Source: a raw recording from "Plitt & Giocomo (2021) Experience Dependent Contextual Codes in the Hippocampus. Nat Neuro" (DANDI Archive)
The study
Head-fixed mice run virtual linear tracks whose appearance is blended between two extremes (morph 0 and 1) during two-photon imaging of hippocampal CA1 through an implanted cannula. It asks how prior experience shapes the representation of position and context. Rare morph mice trained largely on the extremes; frequent morph mice saw all blends equally often.

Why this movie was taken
One of many recordings in the collection, not chosen for its content. Awake male rare morph mouse R3 (CaMKII-cre), CA1 pyramidal layer, GCaMP6f in excitatory neurons (brighter as calcium rises). Left: fluorescence. Right: same field, rise above each pixel's clip median divided by local noise; bright spots are active cells, fine speckle is noise. 140 frames, about 0.32 s apart (5 raw frames averaged, neighbours smoothed, rigidly aligned), 0 to 44.95 s; brief events are blurred. Scale not recorded; no bleaching correction. Laps: 20 (morph 0.25) until 0.9 s; 21 (0.5) 2.8-18.7 s; 22 (0) 20.5-35.8 s; 23 (0) from 37.7 s. Rewards: 11.3, 28.7, 43.3 s. The mouse is slow or still around 10-16, 26-32 and 41-45 s. Licking: 9.4-15.7, 24.8-27.4, 28.5-31.3, 41.3-45.0 s.

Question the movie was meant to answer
Which CA1 cells are active, when, and does activity relate to position, track appearance, running or reward?

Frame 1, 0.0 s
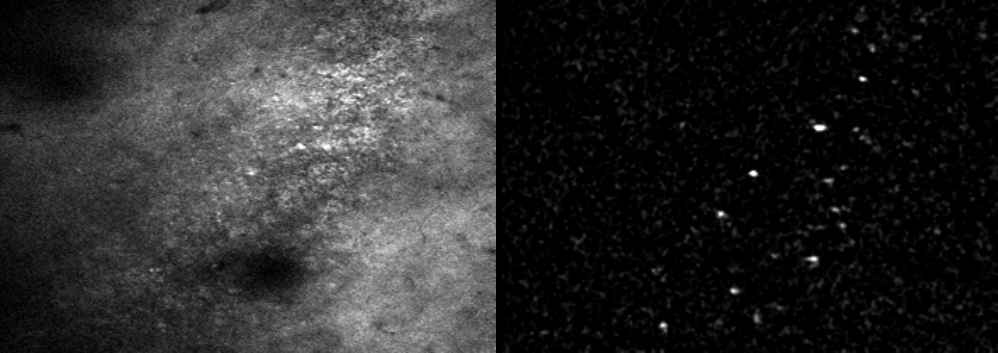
CA1 pyramidal neurons are the main output cells of this hippocampal field, with somata packed into a thin curved sheet and dendrites spreading above and below. They integrate CA3 and entorhinal input while local inhibition, unlabelled here, keeps firing sparse. In other work, many fire only within a place field during running, and changing the surroundings can silence them or shift their fields (remapping). GCaMP6f reports the calcium that enters when a cell spikes, particularly in bursts, and its signal outlasts the spikes by some hundreds of milliseconds. The experiment probes whether tracks blended between two extremes recruit distinct, position-locked ensembles in a mouse that has rarely met the blends.

The mouse is finishing lap 20 (morph 0.25), and the network is in a sparse state: about eight compact, probably somatic, sources stand well above their own baselines, with several weaker ones, while most of the population is quiet. The active cells lie scattered along the oblique band where the grainy texture shows the focal plane cutting the cell-body layer; the smoother surroundings are probably neuropil. They could be cells with fields near the track's end, but equally cells tied to running or decaying from earlier spikes. One frame cannot separate these; recurrence at the same position on later laps would favour place coding.

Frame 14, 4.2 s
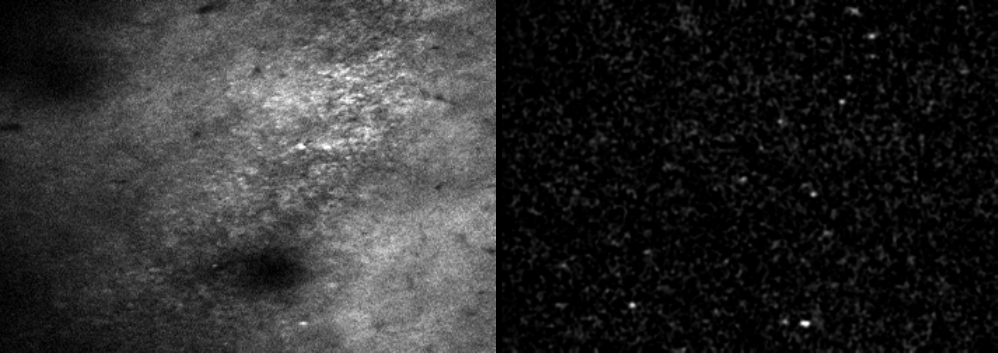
The active ensemble is being replaced within a second or so, as expected if different pyramidal cells take brief turns firing rather than one group staying on. Two of the cells active at the end of lap 20 brightened further over the first half second, then had largely faded by 1.3 s. That rise argues against simple decay from earlier spikes for those two. Different cells were active between laps, including one at the far edge of the labelled layer that stayed bright for over half a second, so firing is not confined to the track.

As lap 21 (morph 0.5) began, another scattered set appeared in the layer. One pair was still detectable, dimmer, at 3.6 s, but most had faded, and a new cell beyond the dark patch, probably a vessel shadow, is now the strongest. The mouse is not in a listed slow period, so a place-field sequence is plausible, but changing running speed or the lap transition could also drive the turnover. Repeats at later lap starts are needed.

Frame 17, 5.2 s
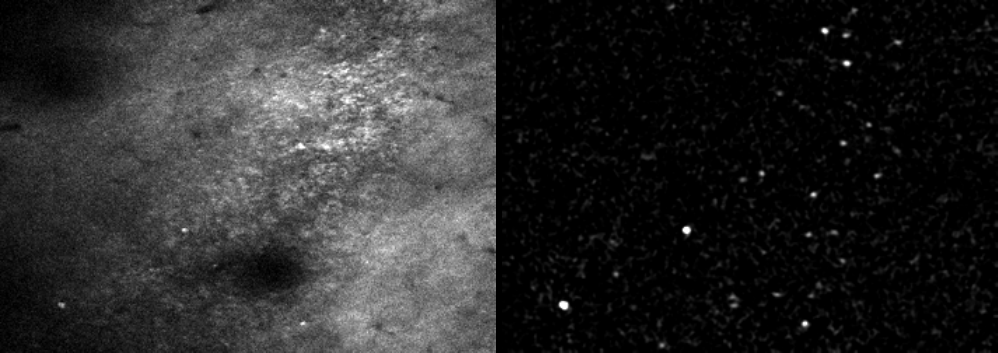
Pyramidal cells are being recruited one after another as lap 21 proceeds, with overlapping calcium transients rather than a single synchronous burst. A cell already faintly active in the mid-layer peaked around 4.5-4.9 s and then dimmed. One at the sparse far end of the layer emerged by 4.5 s, and another between it and the vessel shadow by 4.9 s. These last two are still brightening and now stand out in the raw fluorescence. Their climb probably reflects repeated spikes or bursts, though temporal smoothing stretches the rise. Meanwhile one earlier cell has faded out, and the cell beyond the shadow persists more weakly.

Several cells at the opposite end of the layer also joined from 4.9 s, so the order of recruitment does not follow a sweep along the tissue. That fits known CA1 coding, where neighbouring cells need not share fields. No licking or reward falls here, making reward consumption an unlikely driver; position, visual cues and speed remain confounded.

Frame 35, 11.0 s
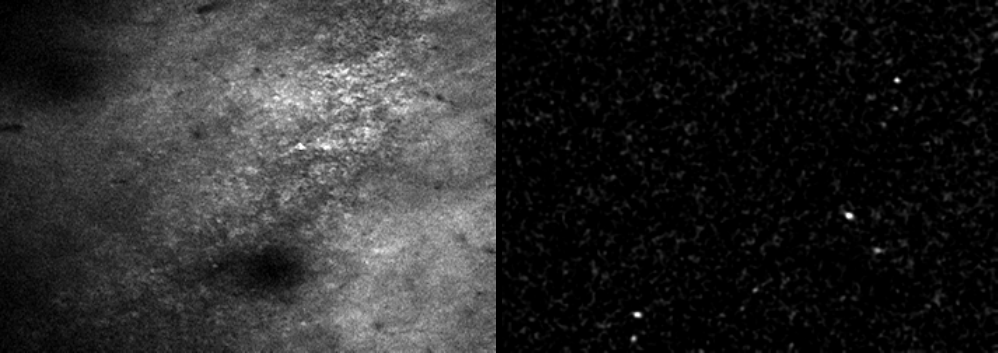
CA1 pyramidal cells keep taking short turns as the mouse runs on through lap 21, slows and starts licking before reward. The two cells still climbing at 5.2 s stayed near their peak to 5.8 s, had dimmed by 6.1 s and were gone by 6.5 s. Two weakly active layer cells strengthened meanwhile, and both had faded by 7.1 s. A source in the smoother tissue beside the layer was active at 7.1 and 8.1 s, possibly an outlying soma or a dendrite.

As licking began and running slowed, one layer cell rose from weak at 9.1 s, stayed near its peak to 10.0 s, then nearly vanished. Only about half a dozen sources now stand out, including a new pair near the sparse end. Slowing may be thinning the ensemble, but it was about as small at 7.1 s, before the slow period. The current cells precede the 11.3 s reward, so delivery cannot explain them; position near the reward site, anticipation, licking or slowing could.

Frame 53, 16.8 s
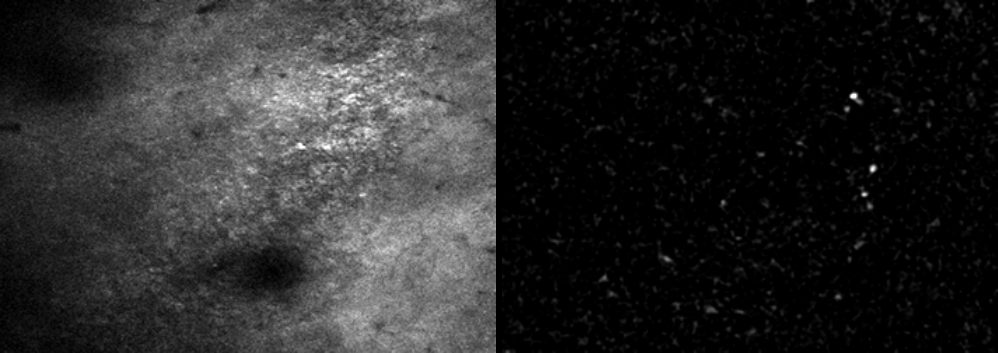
CA1 pyramidal activity thins to almost nothing while the mouse stays slow and licking, then returns as running resumes. One mid-layer cell active before reward persisted to 12.0 s and was gone by 12.9 s. Two other cells stood out at 12.0 s, just after the 11.3 s reward, and were fading by 12.9 s; they could be reward-related, but one delivery cannot show that. Only one clear source remained at 13.9 s and none at 14.9 s, although licking continued, so licking alone does not keep a detectable ensemble active. The layer's texture is unchanged, making loss of focus an unlikely cause.

At 15.8 s, cells at the densely labelled end became active, and by 16.8 s a different handful had replaced them, one at or beside the 13.9 s source. This strengthens the link to running: in other work, movement and theta input favour place-field firing. Position now changes too, and isolated spikes at rest may go undetected.

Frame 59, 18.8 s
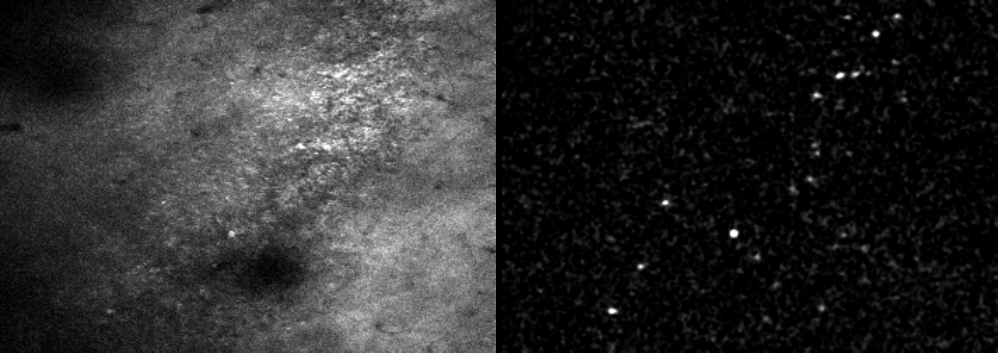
CA1 pyramidal cells are now recruited in quick, overlapping turns as the mouse runs out the end of lap 21, and the ensemble is larger than during the pause. Most of the handful active at 16.8 s faded within a second. A close pair in the mid-layer took over at 17.5-17.8 s and was nearly gone by 18.4 s. One cell beside the vessel shadow rose steeply from 17.8 s and stayed strong through 18.8 s. It is visible in raw fluorescence as a small round soma, and probably fired a sustained burst.

Cells at the densely labelled end joined from 18.1 s, and others toward the sparse end strengthened by 18.8 s. The rise beside the shadow began before the lap ended at 18.7 s, so the transition did not trigger it. Fast running over this last stretch does not recruit a fixed set: none of the dozen or so sources seen at the end of lap 20 (morph 0.25) reappears now at morph 0.5. Running may permit firing, while place and context probably choose the cells.

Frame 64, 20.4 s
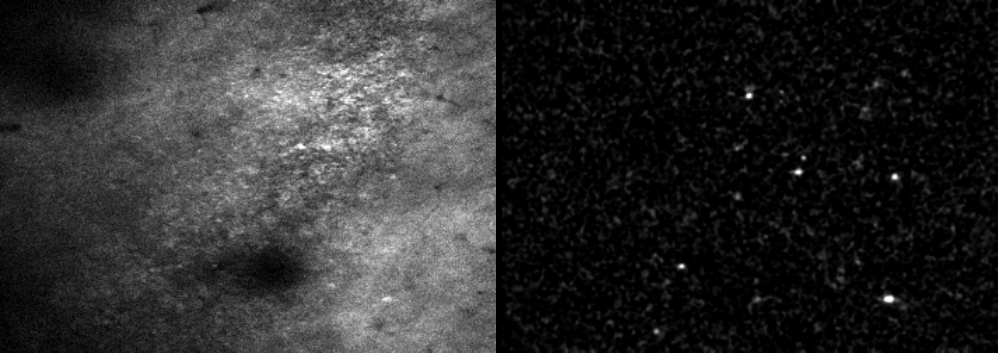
CA1 pyramidal cells keep handing over in the gap between laps 21 and 22, so firing does not need an ongoing lap. The cell beside the vessel shadow that ended lap 21 dimmed by 19.1 s and was gone by 19.4 s, a fall fast enough for GCaMP6f clearance once its burst ended. Most of the densely labelled end's cells faded over the same half second, and one lasted to 19.4 s.

Another mid-layer cell rose abruptly at 19.4 s, held to 20.0 s and had nearly vanished by 20.4 s. A source in the smoother tissue past the shadow instead climbed for about a second and now shows in raw fluorescence, suggesting accumulating spikes in an outlying soma or a dendrite. Three scattered cells stand out just before lap 22 begins, so its start cannot have triggered them.

Only about two of the sources from the gap before lap 21 recur in this one, no more than chance, although the mouse ran at about 60 cm/s in both. Neither running nor being between laps therefore fixes which cells fire; the lap just left may still shape the ensemble.

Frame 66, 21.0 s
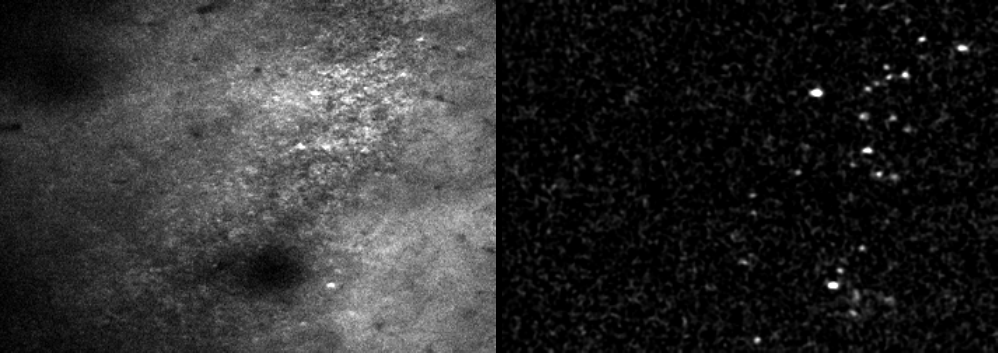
A new CA1 ensemble switches on almost together as lap 22 (morph 0) starts at 20.5 s, the closest this movie has come to a grouped recruitment. Around ten cells, mostly at the densely labelled end, rose from faint or undetectable by 20.7 s, and more joined by 21.0 s. A cell at the band's edge and a source beside the vessel shadow climbed fastest and now show in raw fluorescence, probably after bursts.

The between-lap cells meanwhile switched off: one toward the sparse end faded first, and the outlying source past the shadow held to 20.7 s and was faint by 21.0 s.

About four of the eight or so sources that marked the start of lap 21 (morph 0.5) are back at the same point of this lap, far more than chance, including a close pair at the dense end. That recurrence favours start-of-track firing over a random synchronous event for those cells, although scene onset recurs too. Most of the present group was silent at lap 21's start, so the two starts overlap only partly. Temporal smoothing blurs the exact onset.

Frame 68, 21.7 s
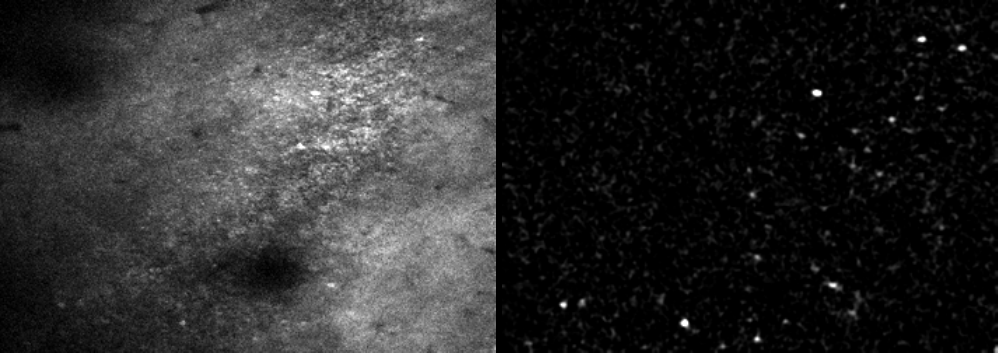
The CA1 ensemble recruited at the start of lap 22 is breaking up unevenly while new cells take over, so the grouped onset is giving way to the staggered turnover seen earlier. Most of the weaker cells at the densely labelled end dimmed or disappeared by 21.3 s, and few remained detectable by 21.7 s, a fall compatible with GCaMP6f clearance after a few spikes. Three cells outlasted them: the strongest in the layer and two at that end's margin, one of which brightened further to 21.3 s. They probably kept firing, whereas the source beside the vessel shadow dimmed.

Toward the sparse end, one cell appeared at 21.3 s and strengthened by 21.7 s, when another joined it. A single synchronous event therefore cannot explain the whole sequence. Successive place fields near the track's start fit. Almost none of these cells fired as the mouse passed the same stretch of lap 21, so the overlap between the two laps is already fading within about a second of the start, as expected if the changed track scenery recruits other cells.

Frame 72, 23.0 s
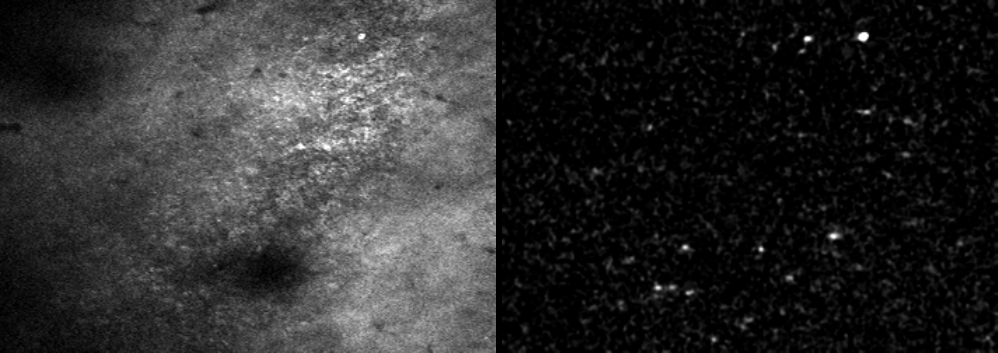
CA1 pyramidal cells complete the handover from the lap-start ensemble, and recruitment continues in overlapping turns along the layer. The three holdouts at the densely labelled end had gone or nearly gone by 22.0 s; the two sparse-end cells held to then and were lost or almost lost by 22.6 s. The source beside the vessel shadow persisted to about 22.3 s before dropping.

At the shadow's edge, one cell peaked around 22.0-22.3 s and an immediate neighbour around 22.3-22.6 s, showing that adjacent cells can fire at separate times. A cell at the densely labelled end switched on abruptly by 22.3 s and stays bright through 23.0 s, visible in raw fluorescence as a compact soma, probably after a sustained burst.

The outermost sparse-end cell is the same one that fired at 4.5-6.1 s on lap 21. Both times it was active as the mouse passed roughly 100-130 cm, good evidence for a place field that survives the change from morph 0.5 to 0. It is an exception: hardly any other cell is shared over this stretch.

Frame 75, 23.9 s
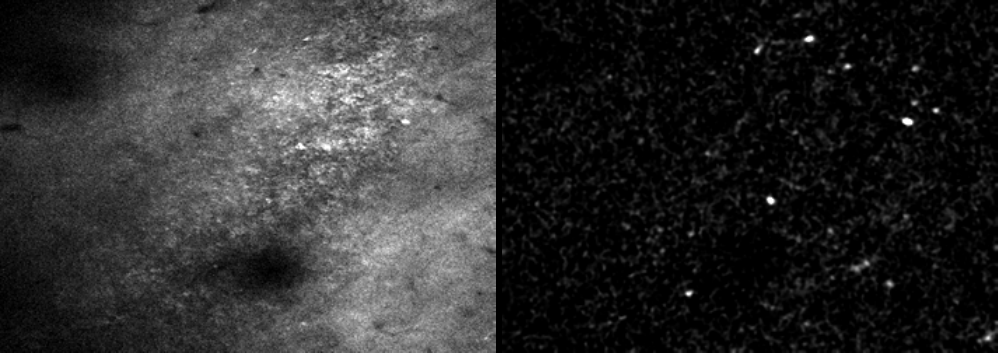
CA1 pyramidal cells continue their relay through lap 22, with individual cells at the densely labelled end rising and falling independently. The cell that dominated at 23.0 s dimmed by 23.3 s and was undetectable by 23.9 s, a fall that fits GCaMP6f clearance after its burst stopped. Its neighbour, already active, strengthened as it faded and remains bright. A third cell, at that end's margin, rose from near baseline by 23.3 s, peaked around 23.6 s and stands out in raw fluorescence, probably after several spikes.

A mid-layer cell switched on by 23.6 s and is now at its peak, while a source in the smoother tissue beside the layer lasted only from 23.3 to 23.6 s. Several weaker cells joined the dense end by 23.9 s.

This turnover precedes licking by almost a second and reward by nearly five, so neither can have triggered it. From about a second into the lap, the cells used here overlap with lap 21's no more than chance, although the mouse covered the stretch at similar speed. Speed alone cannot be choosing them; place combined with track appearance is the better reading.

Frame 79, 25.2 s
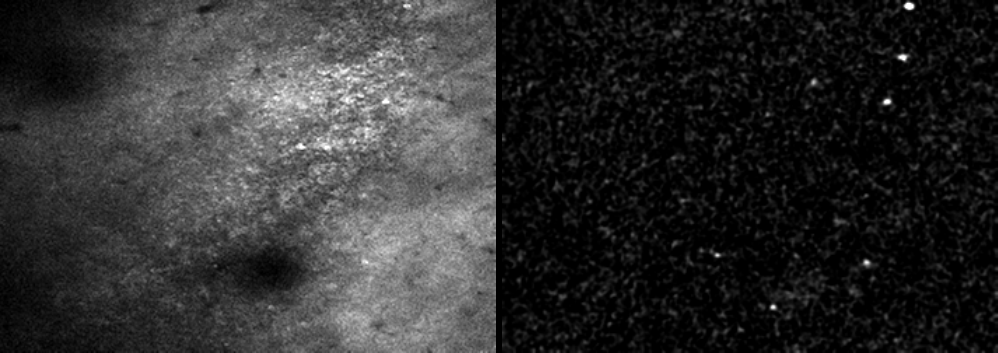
CA1 pyramidal cells hand over almost completely as the mouse brakes from about 46 to 15 cm/s in lap 22, and a smaller set takes their place. The strong cells of 23.9 s at the densely labelled end collapsed within about 0.3-0.6 s, and the mid-layer cell that peaked then had faded to nothing by 25.2 s. Other cells had brief turns in between, each detectable for about a second or less, while a source in the smoother tissue past the shadow switched on by 24.3 s and persists more weakly.

At the densely labelled end, two cells emerged by 24.6 s and strengthened; a third rose from faint at 24.9 s to bright at 25.2 s. The strongest and the third now show in raw fluorescence, probably after bursts.

The first two rose before licking began at 24.8 s, so licking did not trigger them; the third overlaps its onset. Approach position, anticipation or changing speed could recruit all three. The roughly seven active sources recall the thin ensemble before reward on lap 21.

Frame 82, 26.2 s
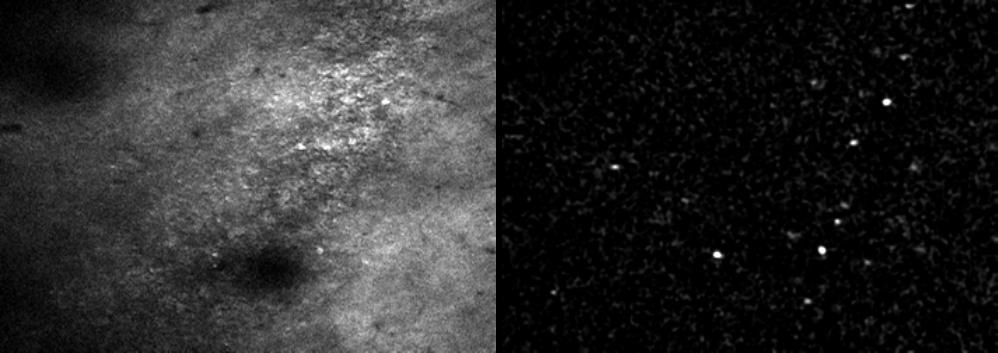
CA1 pyramidal cells keep exchanging places as the mouse licks and slows into the listed slow period of lap 22, and the ensemble has not yet thinned. At the densely labelled end, the two cells that rose before licking held to 25.5 s and were weak by 26.2 s. The third, which rose around lick onset, stays bright in raw fluorescence, suggesting continued firing. The source past the vessel shadow had nearly vanished by 25.5 s.

Replacements arrived in sequence. One cell along the layer's edge appeared by 25.5 s and held. Another beside the shadow went from undetectable at 25.5 s to the brightest source near it at 26.2 s, probably after a burst, while a cell across the shadow climbed steadily. A source in the smoother tissue on the layer's other side peaked around 25.9 s.

With licking ongoing throughout, licking alone cannot explain this turnover. Reward is still 2.5 s away, leaving approach position, anticipation or deceleration.

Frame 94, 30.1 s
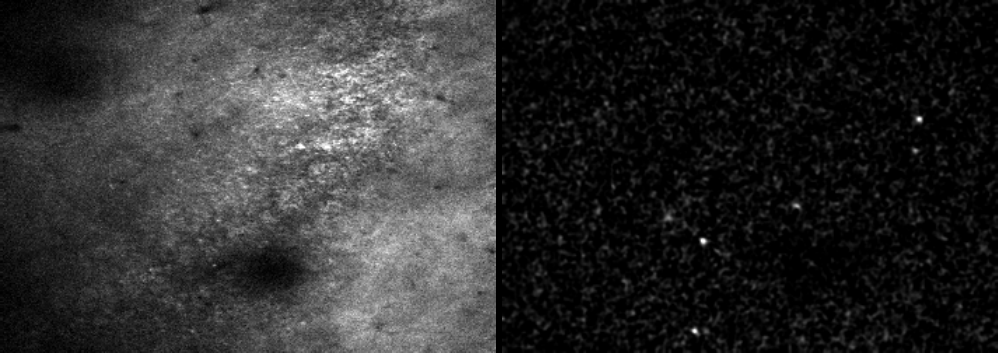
CA1 activity thins again as the mouse comes to a halt in lap 22, with the drop beginning before reward. The cell beside the vessel shadow strengthened to 26.8 s, while another nearby rose then and was still strong at 27.5 s. Both were nearly or wholly gone by 28.1 s, as was the cell across the shadow, fitting GCaMP6f clearance after bursts stopped.

At the densely labelled end, three other cells stood out at 28.1 s but were lost or nearly lost by 28.8 s, leaving only a few weaker sources. Most strong sources had gone by 28.5 s, before the 28.7 s reward, so delivery cannot explain their loss. The lick pause at 27.4-28.5 s might contribute, but lap 21 thinned despite licking. The mouse stops near 304 cm here and stopped near 345 cm on lap 21, so the thinning follows stopping rather than one place.

After reward, a cell at the dense end's margin appeared by 29.4 s and persisted, and two toward the sparse end stood out by 30.1 s. They might reflect reward consumption or firing at rest; ripples cannot be identified here.

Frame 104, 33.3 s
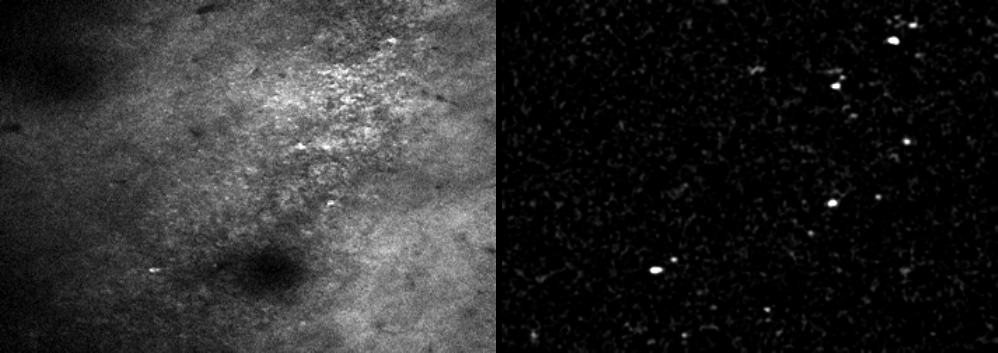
CA1 pyramidal activity falls to a near-silent state while the mouse stands still, then recovers as running resumes at about 32 s, repeating the pattern of lap 21 at a different place (305 rather than 345 cm). The post-reward cells had almost all gone by 30.7 s, leaving one dim source toward the sparse end, and no strong source remained at 31.0-31.7 s. Licking continued until 31.3 s, so consumption again failed to sustain a detectable ensemble.

Recovery came in two steps. By 32.3 s several weak cells were scattered along the layer; a few at the densely labelled end and one beyond the vessel shadow held to 32.7 s, then had largely faded by 33.3 s. A stronger set replaced them: a cell at the dense end and another toward the sparse end grew from weak at 32.7 s, and a mid-layer cell switched on. All three show in raw fluorescence, probably after bursts.

None of these three was active when the mouse moved off on lap 21. Resumed running therefore brings the network back, but does not dictate which cells return; place and context probably do.

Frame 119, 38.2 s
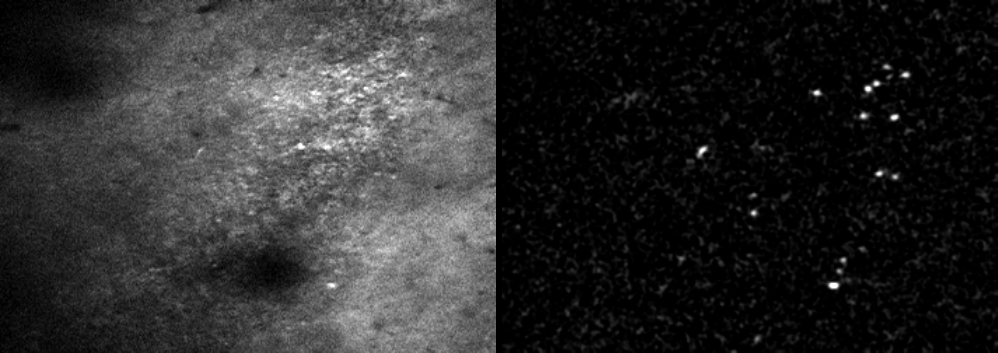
CA1 pyramidal cells replay a familiar running order: the end of lap 22 and the gap after it bring back the cells of the end of lap 20 and its gap, and lap 23's start brings back those of lap 22. The three strong cells of 33.3 s had faded sharply by 34.3 s. A cell beside the vessel shadow dominated at 34.0-35.3 s and was dim by 35.9 s; it lies across the shadow from the cell that ended lap 21 and is a different neuron. Nine of the dozen sources from the last second of lap 20 (morph 0.25) reappear here at morph 0, whereas none did at the end of lap 21 (0.5).

A sizeable ensemble fired between laps. It includes 11 of 13 sources from the gap after lap 20, in nearly the same order, but shares only chance overlap with the gap after lap 21. A curved outlying source, perhaps a dendrite, was new at 37.5 s, before the lap start.

By 38.2 s, about 16 sources stand out, 11 of them seen as lap 22 began. Lap 21 ran between these matching laps, so slow drift cannot explain its different cells. Similar running does not either, leaving place and context.

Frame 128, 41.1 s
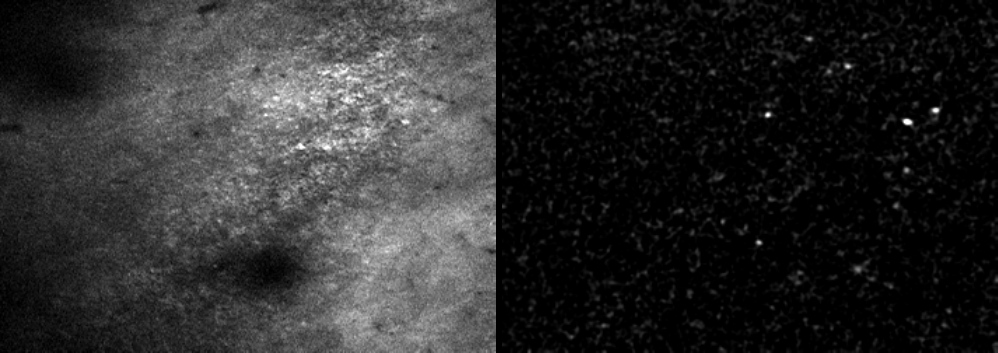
CA1 pyramidal cells retrace lap 22's sequence as lap 23 proceeds, breaking the lap-start ensemble into staggered turns and then thinning as the mouse approaches its slow period. The strong source beside the vessel shadow and the curved outlying source were gone or nearly gone by 38.8 s, and most dense-end cells faded by 39.5 s. A cell at the dense end's margin dominated at 38.8-39.1 s, overlapping two toward the sparse end and one at the shadow's edge that were bright at 39.1-39.5 s. By 40.1 s most had gone, and the dense-end cell that dominated lap 22 at 23.0 s had taken over.

A dense-end pair was active by 40.7 s and persists at 41.1 s, as in lap 22 at 23.6-24.3 s. Licking starts at 41.3 s, so it cannot have triggered them.

About two thirds of these sources had fired over the same stretch of lap 22, in almost identical order, while overlap with lap 21 is at chance. The outermost sparse-end cell, active near 100-130 cm on all three laps, is an exception. This is strong evidence for a sequence locked to the course of the lap and dependent on context. Speeds were similar on laps 22 and 23, so distance and elapsed time remain inseparable.

